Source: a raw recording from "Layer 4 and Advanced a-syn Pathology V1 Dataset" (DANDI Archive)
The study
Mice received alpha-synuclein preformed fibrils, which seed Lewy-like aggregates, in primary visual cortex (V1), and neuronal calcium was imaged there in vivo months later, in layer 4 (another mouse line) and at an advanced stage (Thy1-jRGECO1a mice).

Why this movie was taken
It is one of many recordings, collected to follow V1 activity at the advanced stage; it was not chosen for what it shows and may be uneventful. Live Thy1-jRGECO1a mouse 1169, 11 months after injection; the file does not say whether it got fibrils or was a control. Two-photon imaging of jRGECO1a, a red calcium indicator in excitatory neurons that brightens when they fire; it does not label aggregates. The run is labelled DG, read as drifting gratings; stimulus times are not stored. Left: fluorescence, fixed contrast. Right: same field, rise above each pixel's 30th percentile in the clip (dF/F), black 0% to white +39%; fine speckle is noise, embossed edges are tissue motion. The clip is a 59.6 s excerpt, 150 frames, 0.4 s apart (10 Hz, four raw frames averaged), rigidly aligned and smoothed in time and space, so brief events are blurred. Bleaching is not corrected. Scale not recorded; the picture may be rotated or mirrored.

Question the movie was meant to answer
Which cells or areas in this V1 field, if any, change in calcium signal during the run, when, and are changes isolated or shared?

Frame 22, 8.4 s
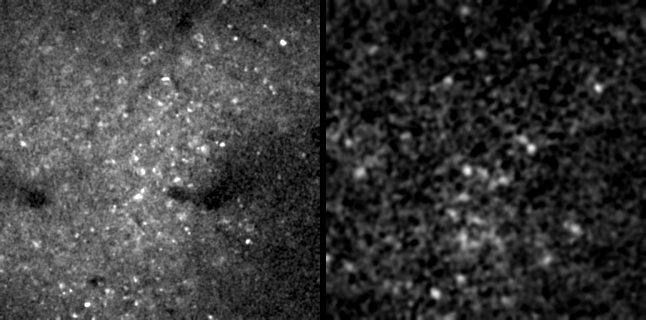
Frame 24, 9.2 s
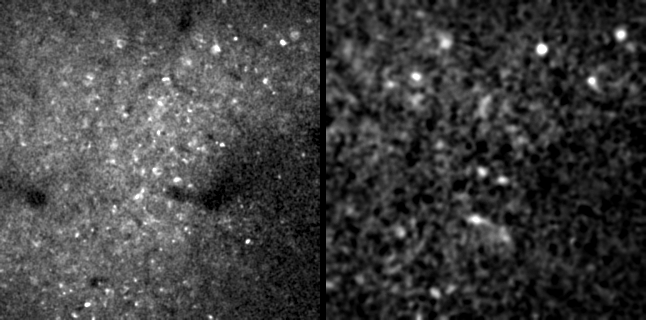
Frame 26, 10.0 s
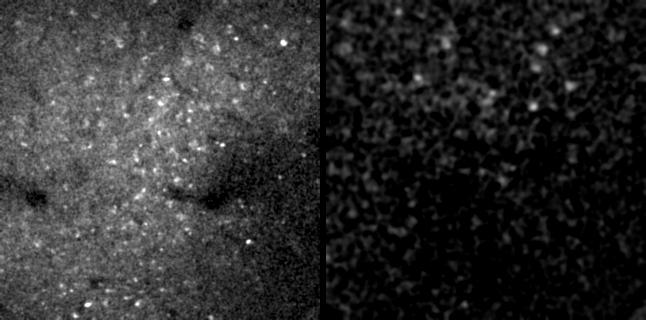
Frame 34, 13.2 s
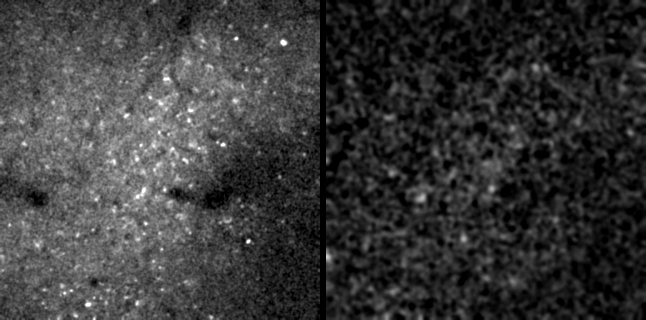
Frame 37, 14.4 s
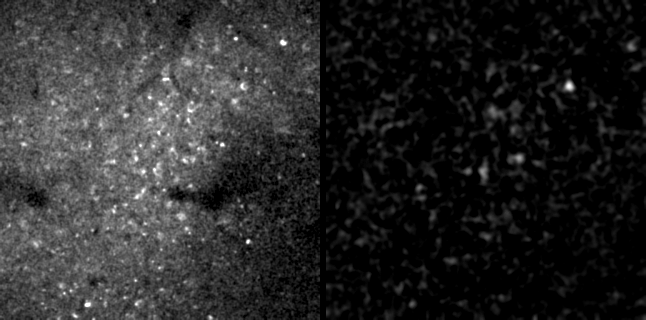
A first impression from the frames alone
One neuron fires repeatedly near the trough of the neuropil beat, opposite to the shared signal. Frames: this compact cell is bright at 3.2, 6.8, 23.2, 30.8, 38.8 and 50.8 s, weakly up at 18.4 s and still up at 59.6 s after peaking from 58.4 s. Nearly all these bouts fall about two seconds after the usual neuropil crest (near 1 s modulo 4 s). The notes treat it as part of a loose pair and do not remark on this constant phase. Inference: the cell may answer grating offset or the blank between gratings, or be released from inhibition when drive stops; a low-pass calcium signal from a delayed onset response is also possible. It skips many beats, so tuning may gate it.

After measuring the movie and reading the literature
One V1 cell tends to peak late
In a recording of mouse visual cortex with a shared four-second rhythm, one nerve cell usually peaked nearly two seconds after the shared crest, but only one of 218 tested cells did this, chance alone gives such a cell in almost half of simulated fields, and no stimulus times exist to explain it.

The decisive tests cannot be run: stimulus times are not stored, and only 60 of the recording's 150 s are here. One runnable test came out against the finding. When peak times are jittered, 44% of simulated fields hold at least one raw trace that falsely locks in this cell's lag range.

What is seen: a compact neuron brightens by up to about 40% in some ten bouts a minute. The field beats at 0.252 Hz, with no such peak in the spontaneous run of the same field. Eight of the cell's nine interior peaks fall 1.2-2.0 s after the mean crest (phases 2.4-3.2 s; R=0.74, jitter p=0.004), both halves agree, and the phase needs no neuropil subtraction. The same cell bursts as strongly in the spontaneous run without this timing (11 peaks, R=0.29; difference p=0.02).

Two parts of the first description fail. The cell is not opposite to the shared signal in general: below 0.2 Hz it follows the field (r=+0.85), and it is opposed only in the beat band (r=-0.48). Nor is its phase constant. Late-minus-early change passes 5% on 9 of 15 beats, the raw sign test gives p=0.61, one peak falls at the wrong phase, and 6 of 14 trough-centred windows have their maximum elsewhere.

It is one cell. Of 218 testable raw traces, 54 lock to the beat; this is the only one between 1.1 and 3.2 s after the crest. The second grating run gave no clear counterpart. After subtraction its 0.25 Hz line beats all 327 spontaneous sites, but its raw line is matched by three. I give stimulus-related late timing about 0.5 and chance with post hoc choice about 0.4.

Could processing have made it? Frame averaging and symmetric 1-2-1 smoothing blur bouts but should not shift their phase (inference). Rigid alignment moved frames by at most 1 px and little motion remains. The right panel's baseline is not used in the raw trace. Excerpting matters more: fifteen cycles were cut from about 37, so a chance run is possible, and bouts at the ends are truncated.

Cause is untested. Grating offset, delayed onset and release from suppression remain; slow decay alone is unlikely, since Thy1-jRGECO1a half-decay is reported at 110-180 ms. The nearest paper opened, PMC4537103, describes late responses in mouse V1 after brief gratings and calls the OFF response well known. Only this cell's lag would be new. Nothing links it to synuclein, because the injection is unknown.

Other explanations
1) Chance phase clustering of a bursty cell, chosen post hoc: about 0.4. For: field-wise chance 0.44 raw, 0.20 subtracted; equally strong bouts unstimulated. Against: agreement of halves; line ratio after subtraction; timing absent in the spontaneous run.
2) Neuropil subtraction or baseline artefact: about 0.03. For: subtraction contributes about 0.027 of the 0.085 amplitude at 4 s, and makes most other apparent antiphase sites. Against: same phase without subtraction.
3) Slow indicator decay delaying an onset response: under 0.05. Against: reported Thy1-jRGECO1a half-decay 110-180 ms (PMC6181368); steepest rises average phase 2.0 s, after the crest. A truly delayed spike response is not excluded.
4) Release from inhibition or suppression by contrast: a subset of the 0.5, untested. The raw fold is -6.6% (SEM 2.2) at the crest, but that is against a detrended mean, not a known blank.
5) Motion: rejected.
6) Alpha-synuclein pathology: untestable, injection group unknown.

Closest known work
Nearest: PMC4537103 (opened in passages). Mouse V1 L2/3 neurons show a late response hundreds of ms after a brief grating flash, lasting about 2 s; it calls the OFF response well known. Same: delayed V1 activity after a grating. Differs: 17-50 ms flashes, late LFP activity not evident above 200 ms, no drifting-grating train. What is left as new: only one cell's lag to the neuropil beat in one clip, not a new response class.
PMC6181368 (opened in passages): Thy1-jRGECO1a V1 responses to drifting gratings, fast decay; no offset cells in the passages read.
PMC5519560 (opened in passages): grating-driven neuropil in V1 is more reliable than cells; over-correction for neuropil gives false delayed peaks. No antiphase cell in the passages read.
PMC7092962 (opened in passages): about half of superficial V1 cells respond to gratings; no offset result in the passages read.
PMC6971207 (opened in passages): grating and grey-screen design; no offset cell in the passages read.
PMC8643497 (opened in passages): fibril-seeded cortex in vivo; no grating result in the passages read.

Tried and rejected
Subtraction as the source. Motion. A population of antiphase cells: most sites at lag 1.5-2.5 s after subtraction have raw phase near the crest or negligible raw amplitude. At line ratio >=12.8 after subtraction, 12 of 376 sites qualify and 2 lie at lag 1.5-2.5 s, this cell and one other; raw, this cell is the only site there. Upper pair member: not locked (14 peaks, R=0.24, p=0.46). Stimulus identity from beat similarity: no clear repeat. Recovering on/off times from beat phase relative to file start: the runs gave no common value. ROI detection in a check over-counted clipped plateaus and was replaced in a check. The MAD peak finder in a check missed this busy cell (no peaks), so I used fixed prominences and varied them. NOT RUN: folding the full 1500 frames and aligning to grating times, because neither is available here.

